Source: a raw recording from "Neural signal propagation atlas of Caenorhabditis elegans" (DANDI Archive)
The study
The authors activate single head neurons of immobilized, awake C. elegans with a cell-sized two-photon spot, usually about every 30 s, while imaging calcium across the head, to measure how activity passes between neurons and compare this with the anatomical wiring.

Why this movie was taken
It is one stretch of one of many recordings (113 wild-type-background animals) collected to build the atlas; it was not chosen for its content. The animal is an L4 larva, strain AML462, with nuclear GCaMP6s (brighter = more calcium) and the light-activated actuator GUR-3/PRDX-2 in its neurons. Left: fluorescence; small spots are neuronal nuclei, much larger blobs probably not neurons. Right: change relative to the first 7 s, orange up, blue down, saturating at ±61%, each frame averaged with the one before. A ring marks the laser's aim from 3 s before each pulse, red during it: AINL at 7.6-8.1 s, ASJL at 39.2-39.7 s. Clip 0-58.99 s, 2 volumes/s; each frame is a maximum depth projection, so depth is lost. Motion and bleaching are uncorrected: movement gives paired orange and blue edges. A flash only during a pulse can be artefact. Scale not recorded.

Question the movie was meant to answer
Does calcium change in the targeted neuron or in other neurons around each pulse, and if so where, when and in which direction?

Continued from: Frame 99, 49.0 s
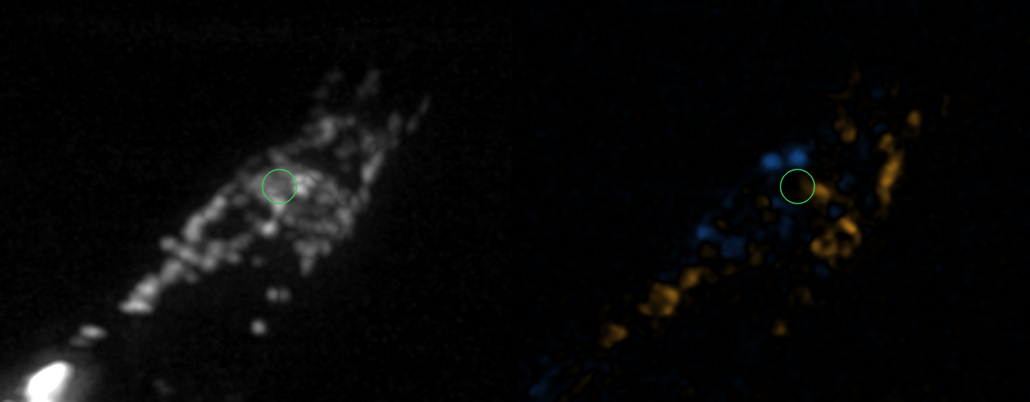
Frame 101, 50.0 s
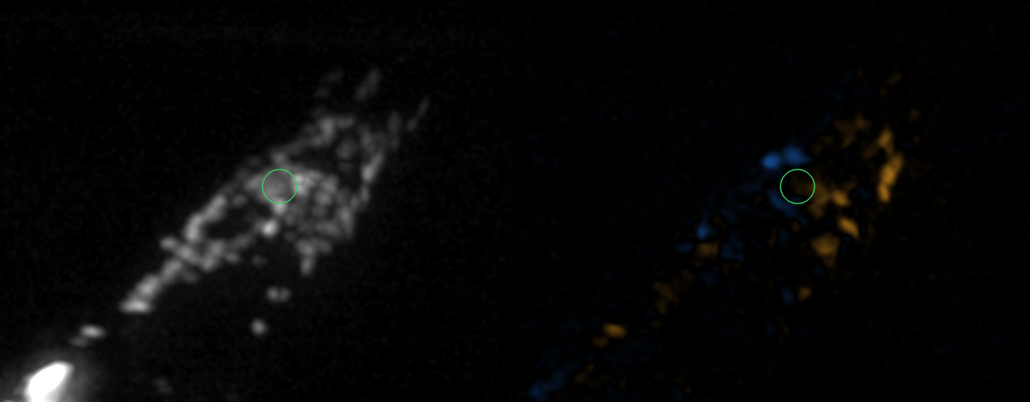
The group of raised nuclei beside ASJL persists about 10.5 s after its light. In the change map the signal broadens anteriorly, and by 50.0 s a separate spot lies ahead of it where a small dip sat at 49.0 s. That dip was momentary flicker: averaged over neighbouring moments, this nucleus has been about 30% above its start for some 2 s, so the spot is probably real calcium in a cell farther from the aim. A dip strengthens along the aim's posterior edge at the same time, and the isolated pair of nuclei develops a side-by-side dip and rise, so a small displacement is superimposed; the nuclei near the aim have moved sideways by far too little to create rises of this size.

The posterior strand's rise largely fades within a second, which weakens the case for recruitment by ASJL. At the AINL site, the hollowed ring resolves into one compact patch and a distinct neighbouring spot, so the hollowing was transient. Signal in the original cells remains raised by 20-30% about 42 s after AINL's light, consistent with slow clearance; the neighbouring spot is the nucleus that rose after 43 s.

The far-edge pair stays low, as it was before ASJL's pulse, while the dip beside the low posterior ganglion nucleus becomes shallower, giving no sign of spreading inhibition.

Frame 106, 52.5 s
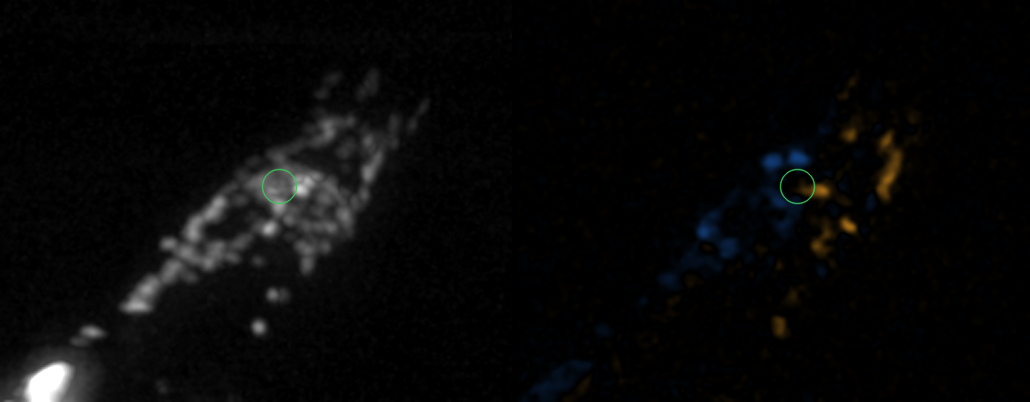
The rise in the nucleus at ASJL's anterior edge reaches its height about 13 s after the light. Averaged over flicker it has climbed steadily since about 42 s to some 35% above its start, or about 40% above its level just before the pulse, and it looks brighter in the fluorescence too. The dips and jumps seen around 51-52.5 s are flicker on top of that climb. Such a gradual, one-way change, beginning within 2-3 s of the pulse after a flat baseline, favours calcium in an off-aim ASJL or a neighbour over movement. The aim itself has also brightened slightly, by about 13%. The spot farther anterior is fading, from about +30% to about +15%, and merges with the band; this is a few seconds' decline, as calcium clearance would give.

Between 51.5 and 52.5 s the posterior strand flips from mildly raised to low, dips widen through the posterior ganglion, and a lone isolated nucleus rises. Such a shared reversal is unlikely to be inhibition by ASJL.

The AINL-site patch shrinks and dims about 44 s after its light, consistent with calcium clearance, while the nucleus beyond, which rose after 43 s, stays compact and raised. The far-edge pair remains low.

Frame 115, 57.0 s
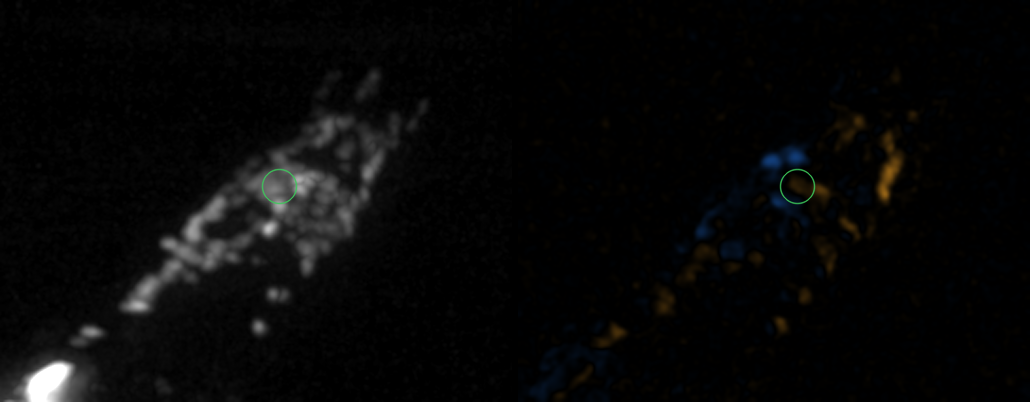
The rise beside ASJL has settled into a plateau about 17 s after the light. In single frames the spot at the aim's anterior edge looks strongest at 53.0 s, then drops at 54.0 s and is dimmer by 57.0 s, but these jumps are the flicker shared across the head. Averaged over them, the nucleus holds at about +30% from 53 to 57 s, so the calcium signal is sustained. A faint rise also fills much of the aim: it has built up gradually to about +15%, which could be slow calcium entry in ASJL or light from raised neighbours above and below it. The dip on the aim's posterior edge means a small displacement is still mixed in.

The AINL site fades to a weak, diffuse trace about 49 s after its light, consistent with calcium clearance nearing completion. The nucleus beyond it, which rose after 43 s, has fallen from about +60% to below +40%, so its activity outlasted ASJL's pulse by only some 15 s before declining.

The posterior strand flips from low to mildly raised again, favouring flicker or movement over recruitment. The far-edge pair remains low and the anterior strip raised, both as before ASJL's pulse.

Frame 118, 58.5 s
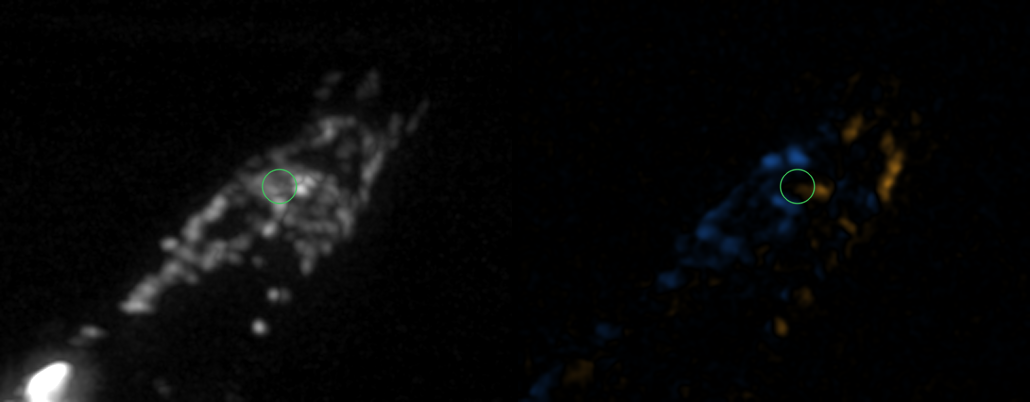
The nucleus at ASJL's anterior edge ends the clip still raised, about 19 s after its light. The faint rise filling the aim at 57.0 s seems to retreat to its anterior side within a second while the edge spot strengthens, but flicker alone can do this: averaged over it, the edge nucleus stays near +30% and the aim near +15%. A probable, modest and sustained response of cells at or beside ASJL therefore remains the best reading. Whether ASJL itself is among them is unresolved, and a slow shift in depth could still contribute.

Dips widen and join through the posterior ganglion as strand nuclei flip from mildly raised to low. They repeat earlier reversals, so flicker or movement is likelier than late inhibition by ASJL. The far-edge pair stays low and the anterior strip raised, both as before this pulse.

The AINL site's diffuse trace thins further, about 50 s after its light, consistent with calcium clearance. Its delayed, prolonged rise is the stronger of the two responses, with the identity of the responding cells unresolved at both sites.

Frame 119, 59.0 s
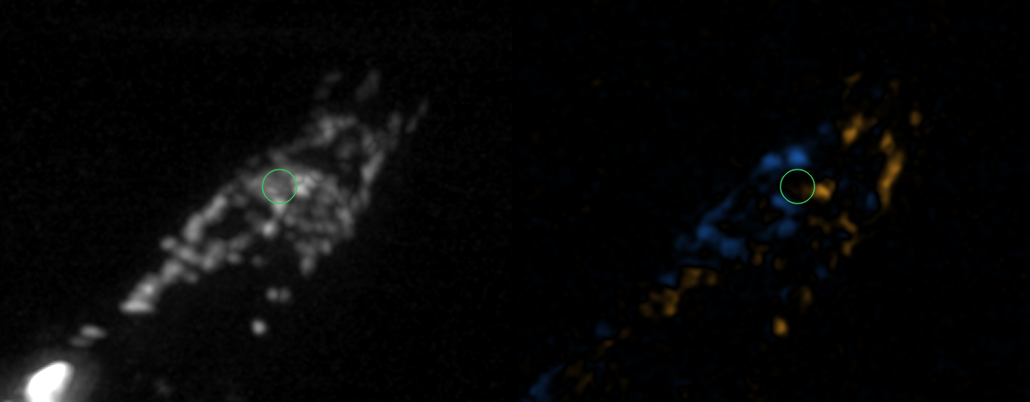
The modest rise beside ASJL persists to the end of the clip, nearly 20 s after its light. The spot at the aim's anterior edge looks stronger and more compact, partly because the map averages in 58.5 s; in the unaveraged fluorescence its nucleus is slightly dimmer than half a second earlier. That small drop is within the head-wide flicker and does not cancel a rise that has held near +30% for about 8 s. Calcium in an off-aim ASJL or a neighbour is the likelier cause, with some displacement in depth not excluded.

Posterior strand nuclei flip from low to mildly raised again as the dips in the posterior ganglion break up. A reversal this fast and shared suits flicker or tissue movement, not late recruitment or release from inhibition. The far-edge pair and posterior ganglion nucleus stay low, as before ASJL's pulse; most of the head has not dimmed, so reduced activity or slow displacement is likelier than general bleaching.

The AINL site's prolonged response has not returned; only weak, patchy rises remain in that part of the ganglion.

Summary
Head neurons combine ongoing activity with signals from synapses, gap junctions and peptides. GUR-3/PRDX-2 lets light activate a chosen neuron, and nuclear GCaMP6s gives a delayed, smoothed report of its calcium.

Fast flicker shared across the head, probably from sampling depth or slight movement in depth, runs through the whole clip and sets the short-term uncertainty; sideways drift is tiny. AINL's light at 7.6-8.1 s gave a brief brightening, mostly artefact. Calcium then rose beside the aim from about 10 s, peaked near +185% at about 13 s and fell by half by about 24 s. A second nucleus, nearer the aim's centre, strengthened from about 16 s and peaked near +90% at 28-30 s. A spot beyond them doubled its signal by 31-33 s. All were weak by 57 s, probably as drive waned and calcium was cleared.

After ASJL's light at 39.2-39.7 s, smaller rises appeared in several nuclei beside the aim: one by 40.5 s, a second by 42-43 s, one at the aim's anterior edge that climbed from 42 s to about +35% and held near +30%, and one farther anterior by 48 s. A nucleus near the AINL site rose at 43-45.5 s.

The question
After AINL's pulse, calcium rises strongly at the target, delayed by about 2 s and lasting tens of seconds (strong at 12.0 and 19.5 s, weaker at 39.5 s). At least two nuclei respond in turn; which is AINL is unresolved, because depth is lost.

After ASJL's pulse, a modest rise in neighbouring nuclei is probable (40.5, 44.0, 49.0, 52.5 s), starting within 1-3 s of the light after a flat baseline. The aim's centre gains only about 15%, late. ASJL may lie off-aim, or its neighbours may respond; a twitch or shift in depth is not fully excluded.

Recruitment of other cells is suggested at both sites but not proved. No fall can be tied to either pulse: the far-edge dip began before AINL's light, and the others are gradual.

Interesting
1. After ASJL's light, nuclei beside it rise one after another over several seconds, and one stays up to the end. Activity could be passing between cells, but stray light, ongoing activity or movement in depth could contribute. My confidence is moderate that calcium rose, low for propagation. Repeated pulses with identified nuclei tracked in the volumes, and mutants lacking synaptic release or gap junctions, would test it.

2. At the AINL site an outer nucleus rises first, and an inner nucleus and a spot beyond peak 15-20 s later, outliving the roughly 30 s stimulus interval. I am confident of separate nuclei and of the duration, not of the cause: recruitment, slower direct activation or slow clearance. ASJL was therefore tested in a network not fully at rest. Longer intervals, voltage imaging and actuator-free controls would help.

3. A nucleus in the far-edge pair falls to about half its signal from before AINL's light, while an anterior strip climbs gradually to about +70%. General bleaching is unlikely because most of the head keeps its brightness; slow opposite changes in network state or local displacement are possible. My confidence is low. Unstimulated recordings with a calcium-insensitive nuclear marker would test this.

